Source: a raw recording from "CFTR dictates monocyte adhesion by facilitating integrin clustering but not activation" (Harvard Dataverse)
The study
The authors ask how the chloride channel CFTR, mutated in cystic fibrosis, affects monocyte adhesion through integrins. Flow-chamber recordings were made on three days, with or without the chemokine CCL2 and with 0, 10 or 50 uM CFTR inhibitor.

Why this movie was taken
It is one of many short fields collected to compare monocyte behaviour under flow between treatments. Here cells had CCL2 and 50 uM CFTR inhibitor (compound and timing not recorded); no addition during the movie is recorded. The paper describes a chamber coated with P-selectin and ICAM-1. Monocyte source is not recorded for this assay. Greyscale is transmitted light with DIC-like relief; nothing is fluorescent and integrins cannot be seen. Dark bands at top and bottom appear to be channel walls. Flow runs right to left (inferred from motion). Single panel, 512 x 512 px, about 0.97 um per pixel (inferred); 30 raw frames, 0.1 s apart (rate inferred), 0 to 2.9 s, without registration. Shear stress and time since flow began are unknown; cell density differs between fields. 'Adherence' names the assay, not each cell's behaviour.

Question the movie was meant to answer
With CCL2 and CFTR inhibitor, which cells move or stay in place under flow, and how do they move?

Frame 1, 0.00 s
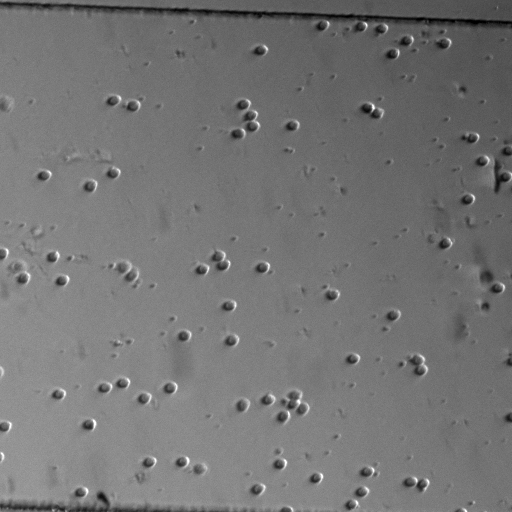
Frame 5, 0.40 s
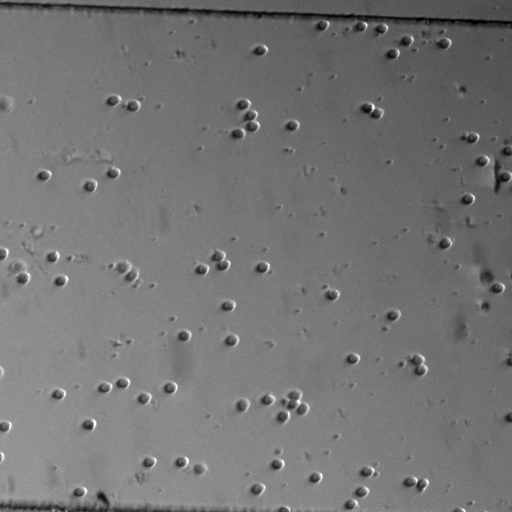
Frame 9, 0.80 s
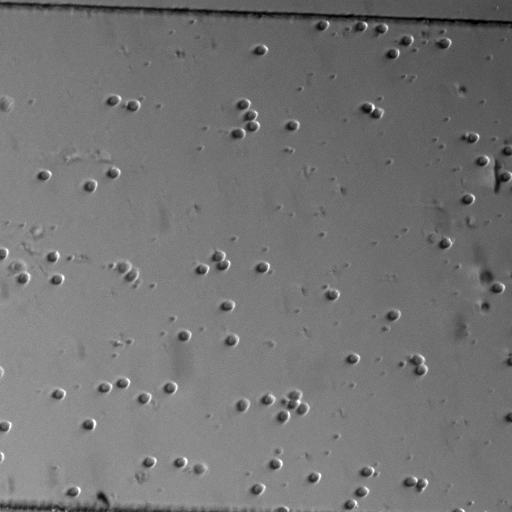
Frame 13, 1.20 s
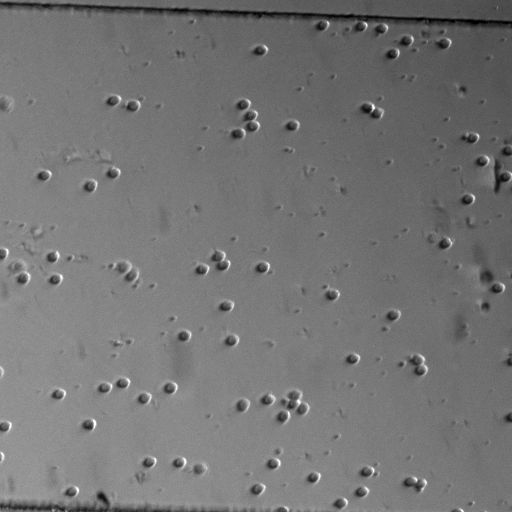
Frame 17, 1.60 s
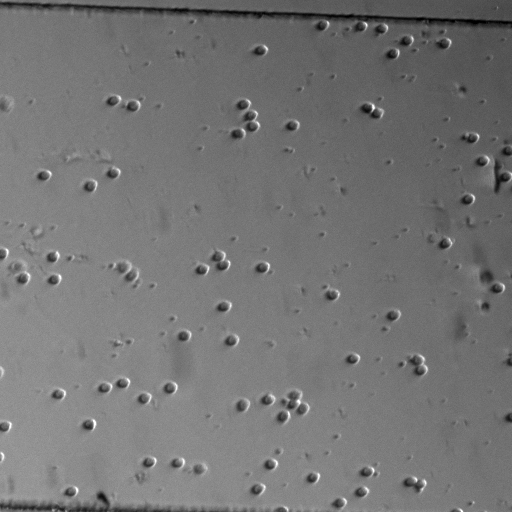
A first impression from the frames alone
Weak holding is concentrated in one strip of the channel. Seen: by my earlier count about eight of 14 cells near the lower wall advance, against about two of 60 elsewhere, and the cells along the opposite wall hold. Known: flow is usually slower close to a side wall, so stronger drag is not the obvious cause. Inference: uneven P-selectin, ICAM-1 or CCL2 may set local holding. If so, field position could mimic a CFTR-inhibitor effect when short fields are compared between treatments.

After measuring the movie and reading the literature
Creeping cells cluster by one wall, once
In this three-second clip seven of the nine slowly creeping immune cells that could be tracked lie along one edge of the flow channel, but two overlapping clips do not clearly repeat this, so a weakly sticking strip of surface is not shown.

What could not be tested comes first: the coating was not imaged, near-wall flow was not measured, and the order of the fields is unknown, so no cause is established.

The observation itself is real. Of 60 well-tracked cells nine crept downstream, and seven of these lie within about 48 um of the lower wall (7/13 against 2/47); an eighth, cut by the image edge, shows in the difference image. The contrast survives a permutation test that allows for the choice of strip (p = 0.005), and does not change with motion threshold. Held neighbours stay put, so drift is excluded, and the frames are raw, so no projection produced it. The statement that the opposite wall holds is thin: five scored cells, none moving, as in mid-channel.

The proposed cause, a strip where the coating holds weakly, is not supported. Fields 1 and 2 are overlapping views of the same stretch of channel, shown by consistent registration offsets. Held strip cells of this field sit at the same places in field 1 (6/6) and field 2 (3/3), and held cells of field 1 are found again in the strip at least as often as elsewhere (6/9 against 24/66). None of the tracked strip creepers has a held counterpart at its start.

The direct same-place comparison is weaker than it first looked. Field 1 has 1/10 strip movers against 6/12 here at a 3 px threshold (p = 0.07), but 2/10 at lower thresholds (p = 0.20), because three cells touching the wall line in field 1 also crept slightly, two of them outside the shared part. Field 2 cuts off the lowest part of the strip; in what both see the counts are 2/5 and 0/3. A narrow weak border is therefore not excluded.

I lean to a temporary group of weakly tethered cells in the wall lane (about 40%). That is inference: no arrivals were seen, and a probe that recovered synthetic fast cells identified no passing cell. A general low-shear border effect is the main rival: in fields 1 to 3 creepers are over-represented near either wall (16/65, 9.9 expected, p = 0.016), but the lower wall alone is not (p = 0.18), field 4 without CCL2 tends the other way, and all five other movies together show no excess (33/95, 29.1 expected, p = 0.15). The nearest opened paper, PMC6008471, already describes slow rolling on ICAM-1 at side walls.

Field position as a confounder remains possible but was not shown: fields 1 and 10 span nearly the whole channel width, so one strip supplies 17/144 and 13/60 scored cells. In field 10, however, it supplies seven of nine movers, so a mover count from such a clip can be dominated by one strip. The source paper could not be opened; the record says nothing on position.

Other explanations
1. A general side-wall zone (lower shear, more slow creeping near both walls), about 25%. For: CCL2 fields 1-3 pooled, either wall within 50 px, 16/65 movers, 9.9 expected, p = 0.016; published side-wall slow rolling (PMC6008471). Against: lower wall alone in those fields 8/35, 5.7 expected, p = 0.18; f10 upper wall 0/5; NA field 4 10/22, 12.8 expected; all five pooled 33/95, 29.1 expected, p = 0.15. Several cut-offs tried; fields overlap.
2. A lasting weak strip from uneven P-selectin, ICAM-1 or CCL2 (about 20%). For: the f10 contrast; slight creeping of three wall-line cells in f1. Against: residents stay in the strip; movers near walls are not clearly faster (median 8.3 v 7.3 px, p = 0.17). Neither excludes a patchy or very narrow weak border.
3. Chance clustering of few movers (about 14%). For: 9 movers, selected field, no repeat. Against: scan-corrected p = 0.005.
4. Drift or tracking artefact (about 1%): held neighbours do not move.

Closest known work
Nearest: PMC6008471 (opened, passages): leukocytes in microchannels coated with ICAM-1, CXCL12 and SDC4; side-wall and centre adhesion scored separately, ICAM-1-mediated slow rolling visible on side walls when red cells are present. Same: position across the channel matters for slow rolling. Differs: cells on the side walls, after expansions, with red cells; here cells lie near one wall, with CCL2 and inhibitor. What is left as new is only one three-second instance with movers near one wall, not clearly repeated.
PMC2740820 (opened, passages): leukocyte margination to side walls; delivery, not holding.
PMC5663538 (opened, passages): selectin rolling persistence in a device made for uniform contact; no side-wall analysis in the passages.
PMC6683170 (opened, passages): adherence channels; nothing relevant found.
PMC3110418 (abstract only): rolling on deliberately patterned receptors.
PMC13685610 (opened, passages): no position effect seen.

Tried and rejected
Drift and frame artefacts: none in the main movie; NA+50 field 7 drifts 4 px and was corrected. Strip width, motion threshold and scan correction: the single-field result survives, but the same-place contrast with fields 1 and 2 does not stay significant. Speed near walls v centre: no clear difference. First search for fast objects had no control and does not count; the repeat found synthetic fast cells and a streak, and in f10 only fragments at the known mover passing its neighbour. A faint, fully blurred streak could still be missed. Registering field 3 to the others: no consistent offset. Where only one wall is in view (fields 2, 3, both NA fields) the other distance assumes a 500 px channel.

